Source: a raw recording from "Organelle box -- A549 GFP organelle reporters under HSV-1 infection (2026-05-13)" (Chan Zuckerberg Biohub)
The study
Live A549 human lung adenocarcinoma cells, each well carrying one GFP-tagged organelle marker, were left uninfected or given mCherry-tagged herpes simplex virus 1 at MOI 3 and imaged by spinning-disk confocal every 3 h.

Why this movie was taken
It is one of 16 infected fields with the GOLGA2 marker, alongside 9 uninfected fields in well A2; it was not chosen for what it shows and may be uneventful. Top left: GFP-GOLGA2 (Golgi apparatus), maximum projection that may not span the cells' whole depth. Top right: label-free phase, one plane. Bottom left: viral mCherry, which fills infected cells, one plane. Bottom right: Hoechst (DNA), one plane. Eight frames at 0, 3, 6, 9, 12, 15, 18 and 21 h after virus addition; 0.352 µm per pixel. Fluorescence is shown at gamma 0.7 with fixed contrast, and the brightest parts can saturate. There is no correction for bleaching, drift or focus. Cells can move, divide or detach unseen between frames; fields of one well may overlap and are not independent replicates.

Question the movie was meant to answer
Do the Golgi marker, cell shape, nuclei and viral mCherry signal change over 21 h after virus addition, and if so when and in which cells?

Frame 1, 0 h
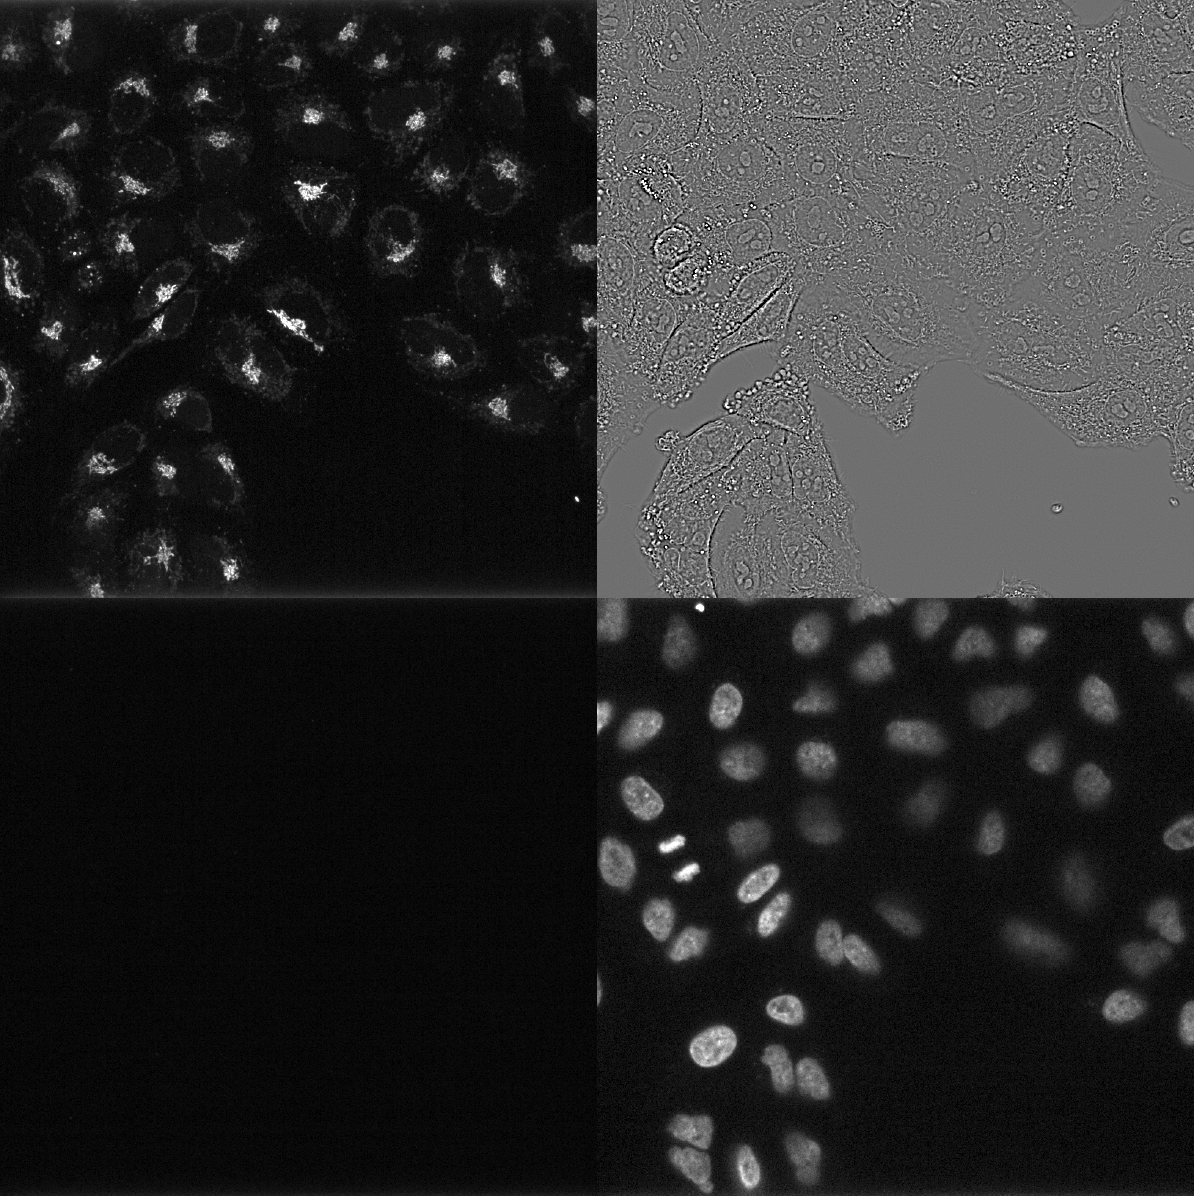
These A549 cells are a flat epithelial sheet with open gaps, and each keeps its Golgi as a compact ribbon beside the nucleus. GOLGA2 (GM130) is a cis-Golgi matrix protein that helps tether vesicles and link stacks. In other work, the ribbon is held near the centrosome by microtubules and dynein, so GFP-GOLGA2 reports how that membrane system is organised. HSV-1 delivers its DNA to the nucleus, expresses genes in waves, and later uses Golgi and post-Golgi membranes for glycoprotein processing, envelopment and export; Golgi fragmentation has been reported late in infection. The experiment asks whether and when that happens here, with mCherry marking cells that express viral genes.

At 0 h the sheet looks uninfected: mCherry is at background everywhere, as expected before viral proteins accumulate, so virus may already be bound without being visible. Most cells have one dense juxtanuclear GOLGA2 cluster with fainter surrounding puncta, are well spread, and have smooth oval nuclei, often with clear nucleoli in phase. One rounded pair holds two parallel bars of condensed DNA, so a cell is finishing division, probably in late anaphase or telophase. Its GOLGA2 is scattered in small puncta, consistent with normal mitotic Golgi disassembly, a useful caution that dispersal alone does not signify infection.

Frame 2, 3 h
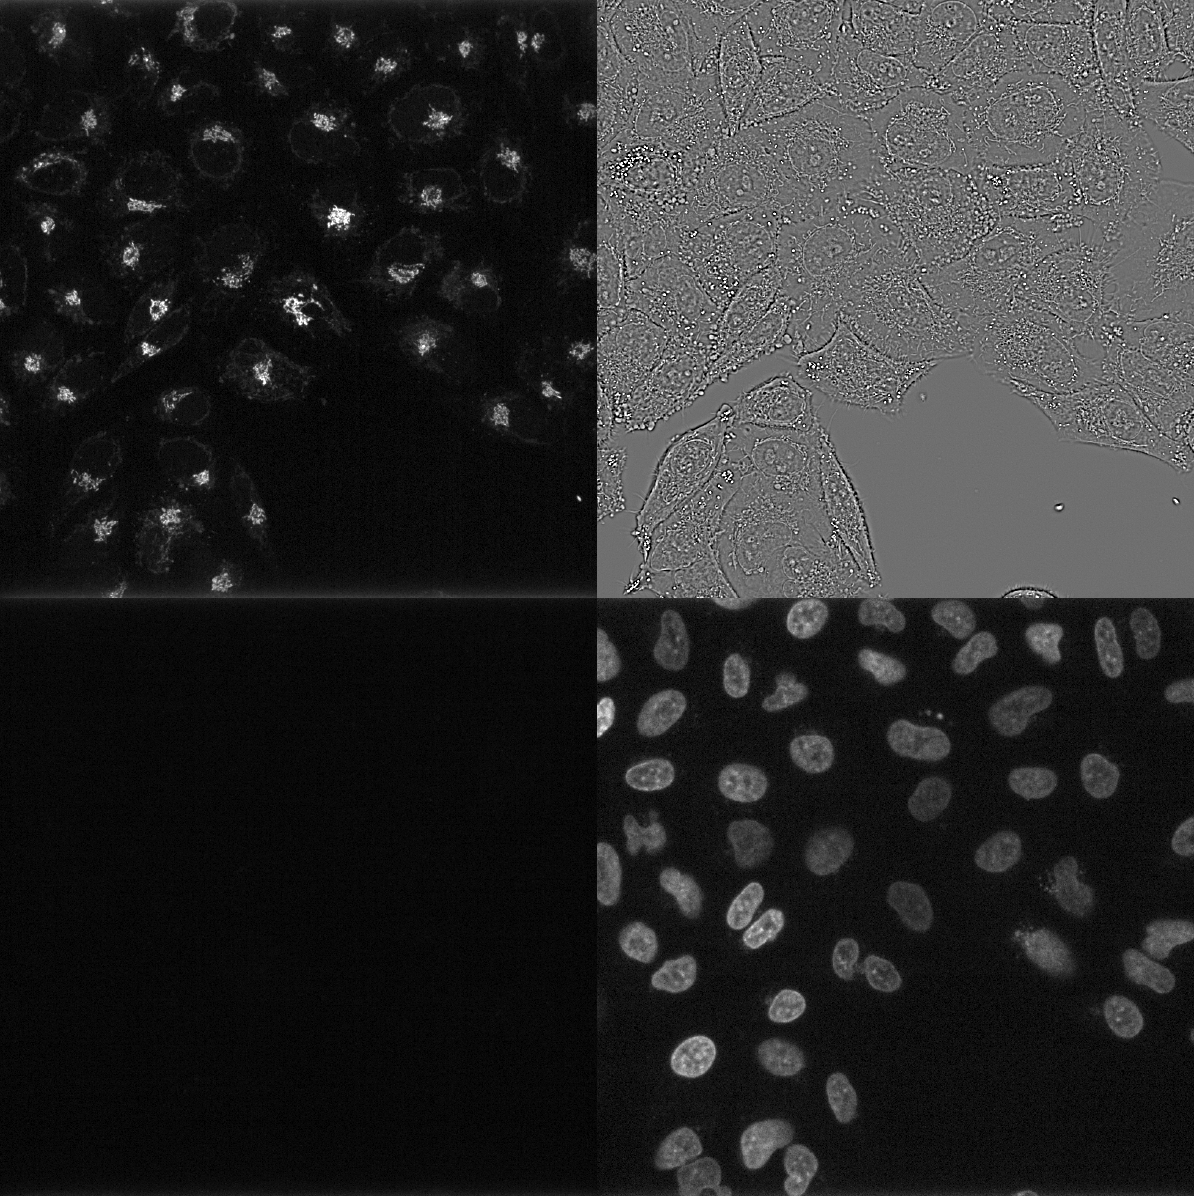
Three hours in, the sheet still behaves like an uninfected epithelium: mCherry stays at background in every cell. HSV-1 entry and immediate-early transcription can be under way by now in other work, so this silence means only that too little reporter protein has accumulated to detect.

The Golgi ribbon holds. Most cells keep a compact juxtanuclear GOLGA2 cluster, and the few looser ones, including a branched ribbon in a cell bordering the gap, stay within the variety seen at the start. The dividing cell has finished mitosis: its condensed DNA bars and rounded bodies are gone. Two interphase nuclei nearby, one deeply lobed, are probably its daughters; both sit beside compact GOLGA2 clusters, consistent with post-mitotic Golgi reassembly.

Edge cells have shifted and reshaped, and one has lost most of its surface blebs, showing ordinary motility. Nuclei look crisper mainly because focus improved, so their sharper chromatin, and the Hoechst puncta outside a few nuclei, cannot be read as viral changes.

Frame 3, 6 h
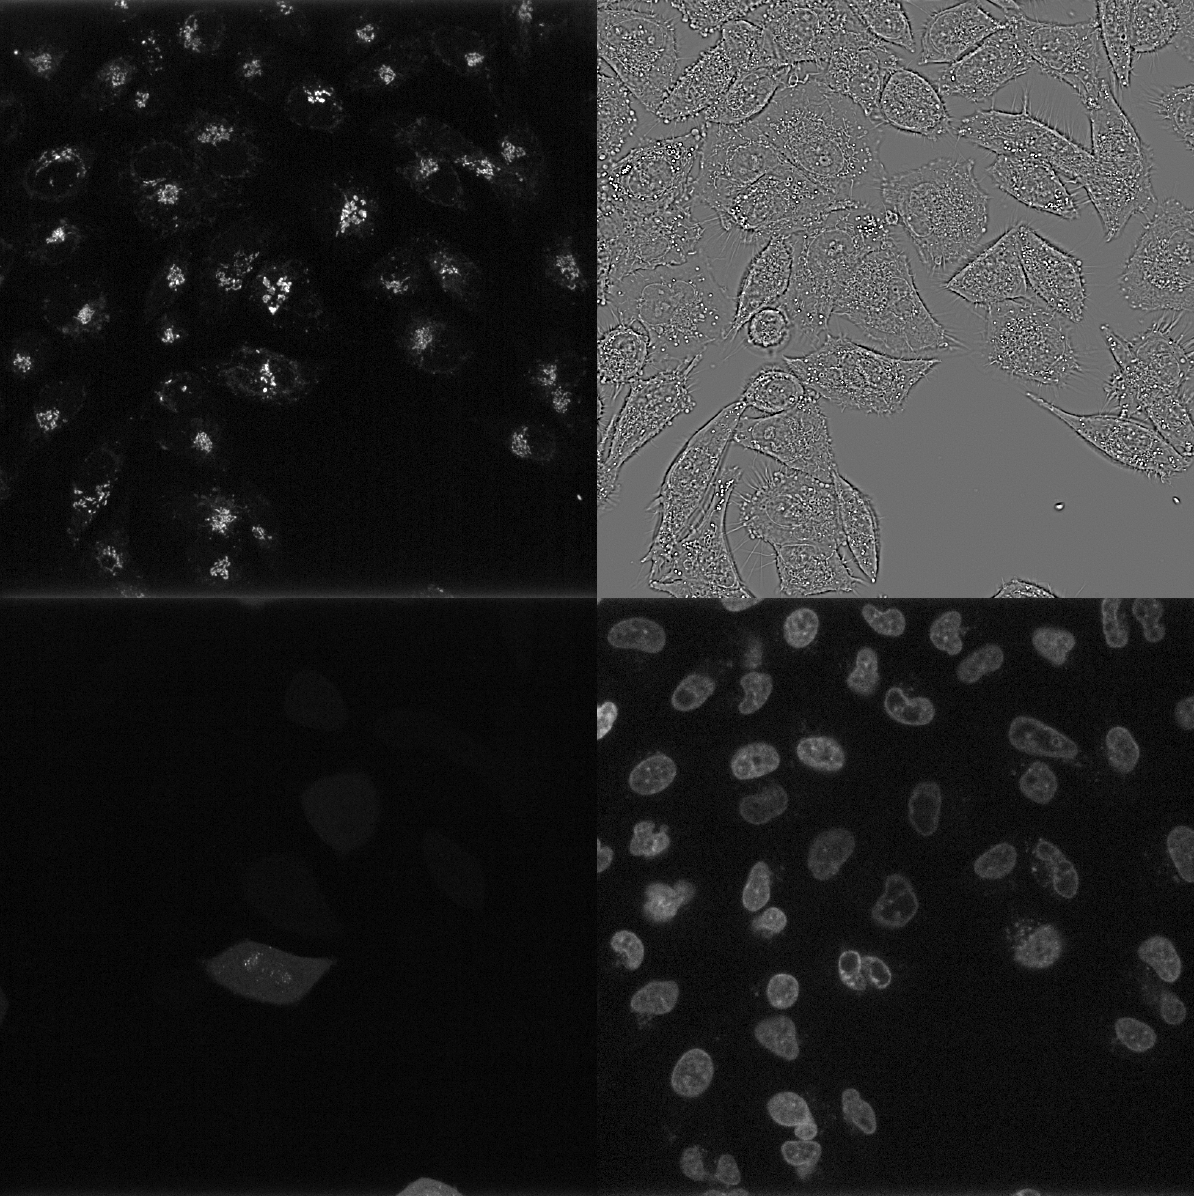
Infection has become visible, and viral DNA replication is probably under way in the leading cells. mCherry is clearest in a binucleate cell beside the gap, with puncta over both nuclei, plus a cell at the field's lower edge; several central and upper cells are fainter. In the binucleate cell and most of the faint ones, Hoechst now thins in the nuclear interior and outlines the rim. In other work, HSV-1 replication compartments grow and push host chromatin outward this way (PMC6832731). Focus alone would not single out mCherry-positive cells, and few nuclei in uninfected fields look like this.

Their Golgi is reorganising but still juxtanuclear: in at least two central cells GOLGA2 has gone from a compact or branched ribbon to coarse, separate clumps, suggesting early ribbon breakup or swelling rather than full dispersal.

Across the sheet, cells pull apart, leaving gaps and fine retraction fibres, and a few round up. Uninfected fields do the opposite over the same hours, spreading and closing their gaps, so the retraction goes with virus exposure rather than with imaging. Many retracting cells lack detectable mCherry, so they may be infected below detection or responding to neighbours or to the inoculum.

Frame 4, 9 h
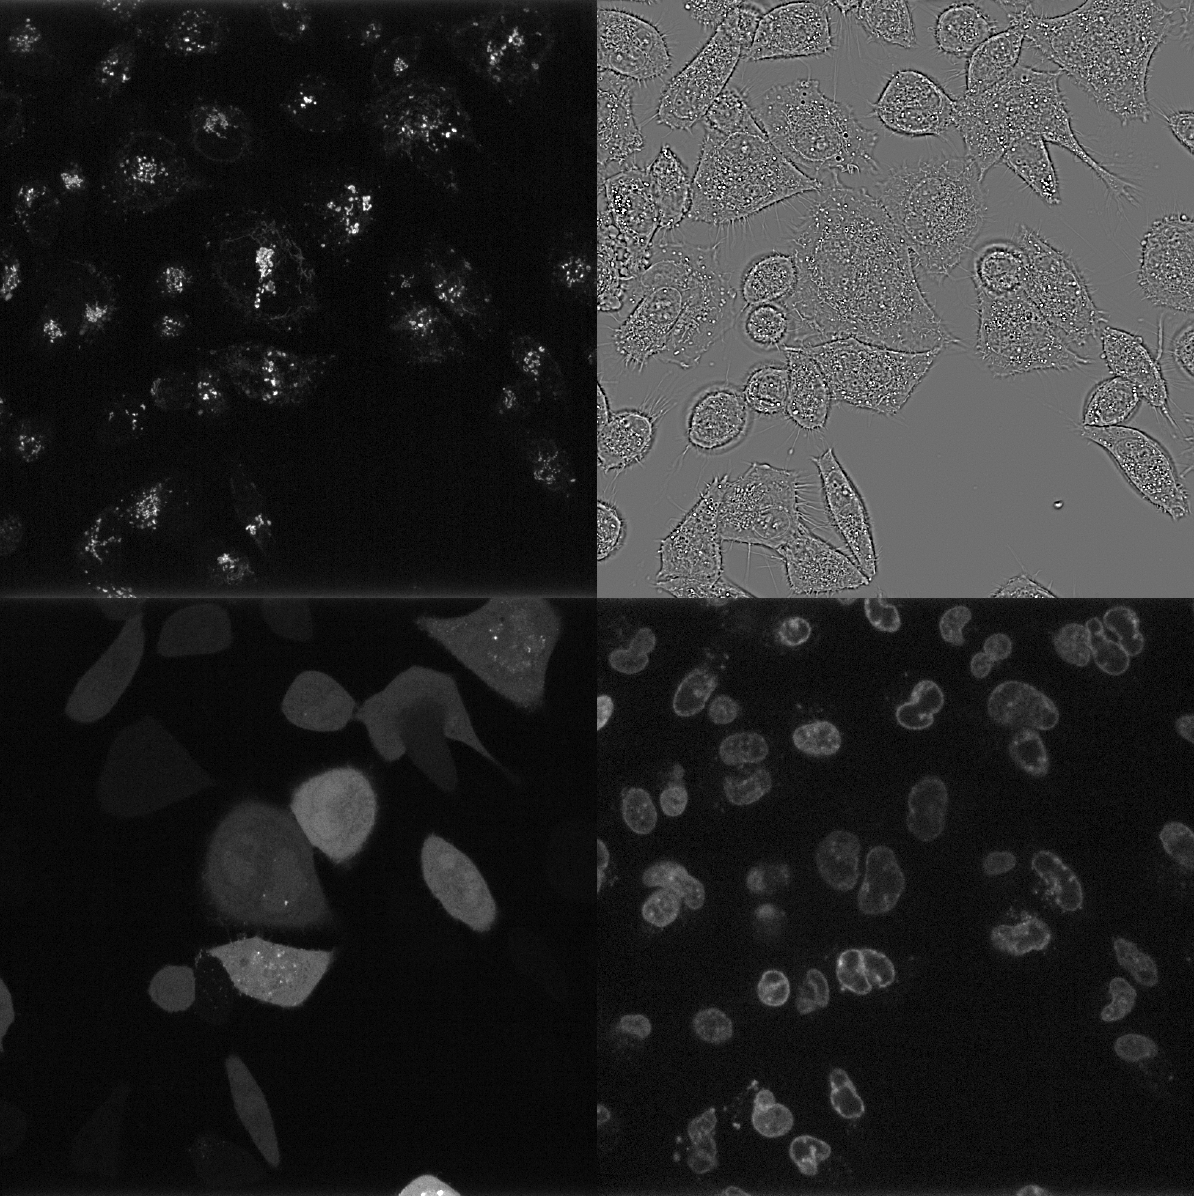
Infection is moving into strong viral gene expression, and infected cells are probably fusing in several places. mCherry rises sharply in the binucleate cell beside the gap and in cells that were barely detectable at 6 h, and many others now show it. The spread in level fits unequal viral dose or start time.

In the centre, two nuclei that each had their own GOLGA2 cluster now lie in one broad mCherry-positive cell, flanking a single elongated Golgi mass. Fusion followed by Golgi merging would explain this; HSV-1 envelope glycoproteins can drive it (PMC8472851). At the upper right, nuclei that lay in separate cells at 6 h are packed together in one large cell with even mCherry, so fusion is likely there too. In the upper left, two nuclei now share one faintly positive cell.

The response of the Golgi is uneven: it stays in coarse clumps in the bright cell above the central pair, spreads into separate clumps in the binucleate cell and scatters in some upper cells, yet remains compact elsewhere. Rim-weighted Hoechst is more widespread, consistent with expanding replication compartments. Retraction and rounding continue, including in cells without detectable mCherry. Uninfected fields keep spreading, so this is tied to virus exposure, but what triggers it in reporter-negative cells is unresolved.

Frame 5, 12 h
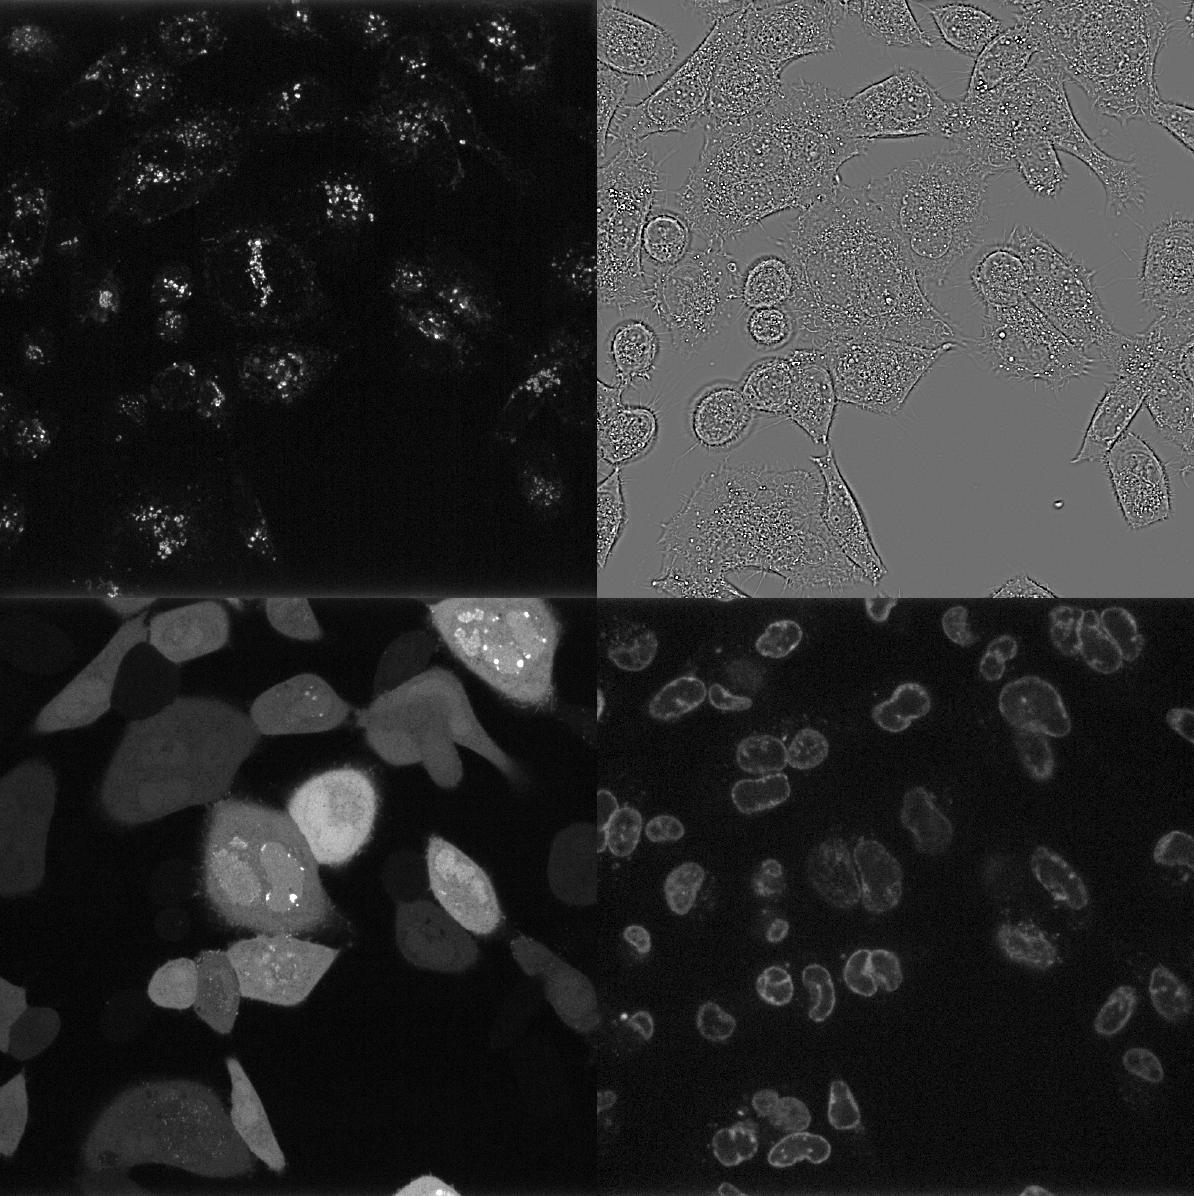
Cell-cell fusion is now well supported and continuing. In the upper left, the faintly mCherry-positive cell that already held two nuclei has joined a dark neighbour: three nuclei share even mCherry, and their separate GOLGA2 clusters form a loose band. In the lower left, several adjoining cells have likewise become a broad, multinucleate cell with faint mCherry and grouped GOLGA2 clumps. Viral glycoproteins probably drive this. Shared cytoplasm can spread mCherry, so a newly positive area need not mean a separate infection.

Viral expression also advances: mCherry rises in most positive cells and stands out more strongly over both nuclei of the central syncytium, with bright foci around one. Similar foci or patches appear in other cells. Replication or assembly sites are possible, but aggregates are not excluded. Hoechst is now rim-weighted in most measurable nuclei, and the two central nuclei have enlarged and press together.

The Golgi fragments further without fully dispersing: the bright central cell's coarse clumps become smaller, separate puncta, while the syncytium's Golgi stays in one beaded column. Some rounded cells still lack clear mCherry, so rounding does not track reporter level.

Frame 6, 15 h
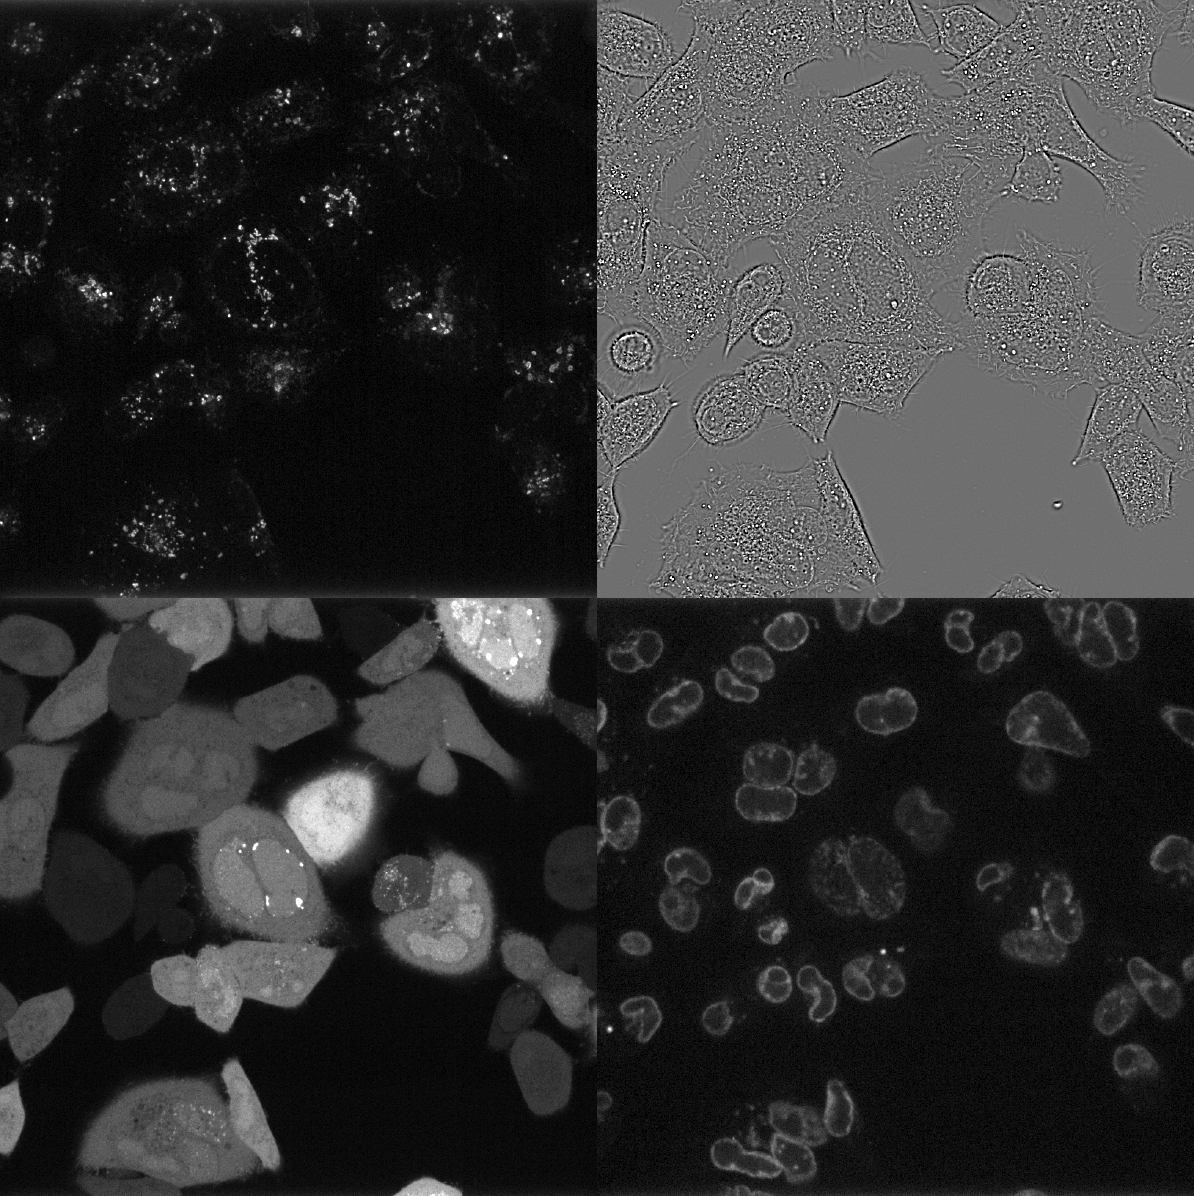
Fusion is spreading, and the Golgi now fragments within the syncytia as well. Right of centre, the bright cell and its dim neighbour have become one cell with a single intermediate mCherry level, as expected when cytoplasms mix. It curves around a dimmer, speckled round cell, about half as bright, that keeps a sharp boundary, so that one has probably not fused. Near the lower centre, by contrast, three adjoining cells stay separate: the middle one, the dimmest at 12 h, has overtaken both neighbours, which points to its own viral expression rather than shared cytoplasm. Cells at the upper left and lower right also turn clearly positive.

In the central syncytium, the GOLGA2 column breaks up and puncta extend around the nuclei; microtubule reorganisation or altered membrane traffic could cause this. In the new fusion, clusters instead gather between the nuclei amid haze. mCherry foci persist beside the central nuclei, favouring stable structures or aggregates, while Hoechst there stays weak and grainy.

On the left, a rounded cell at 12 h has gone, and a broad, dim cell with two nuclei lies in its place, so it has probably fused with its neighbour. Another rounded cell nearby has partly respread, so rounding is reversible and need not mean death.

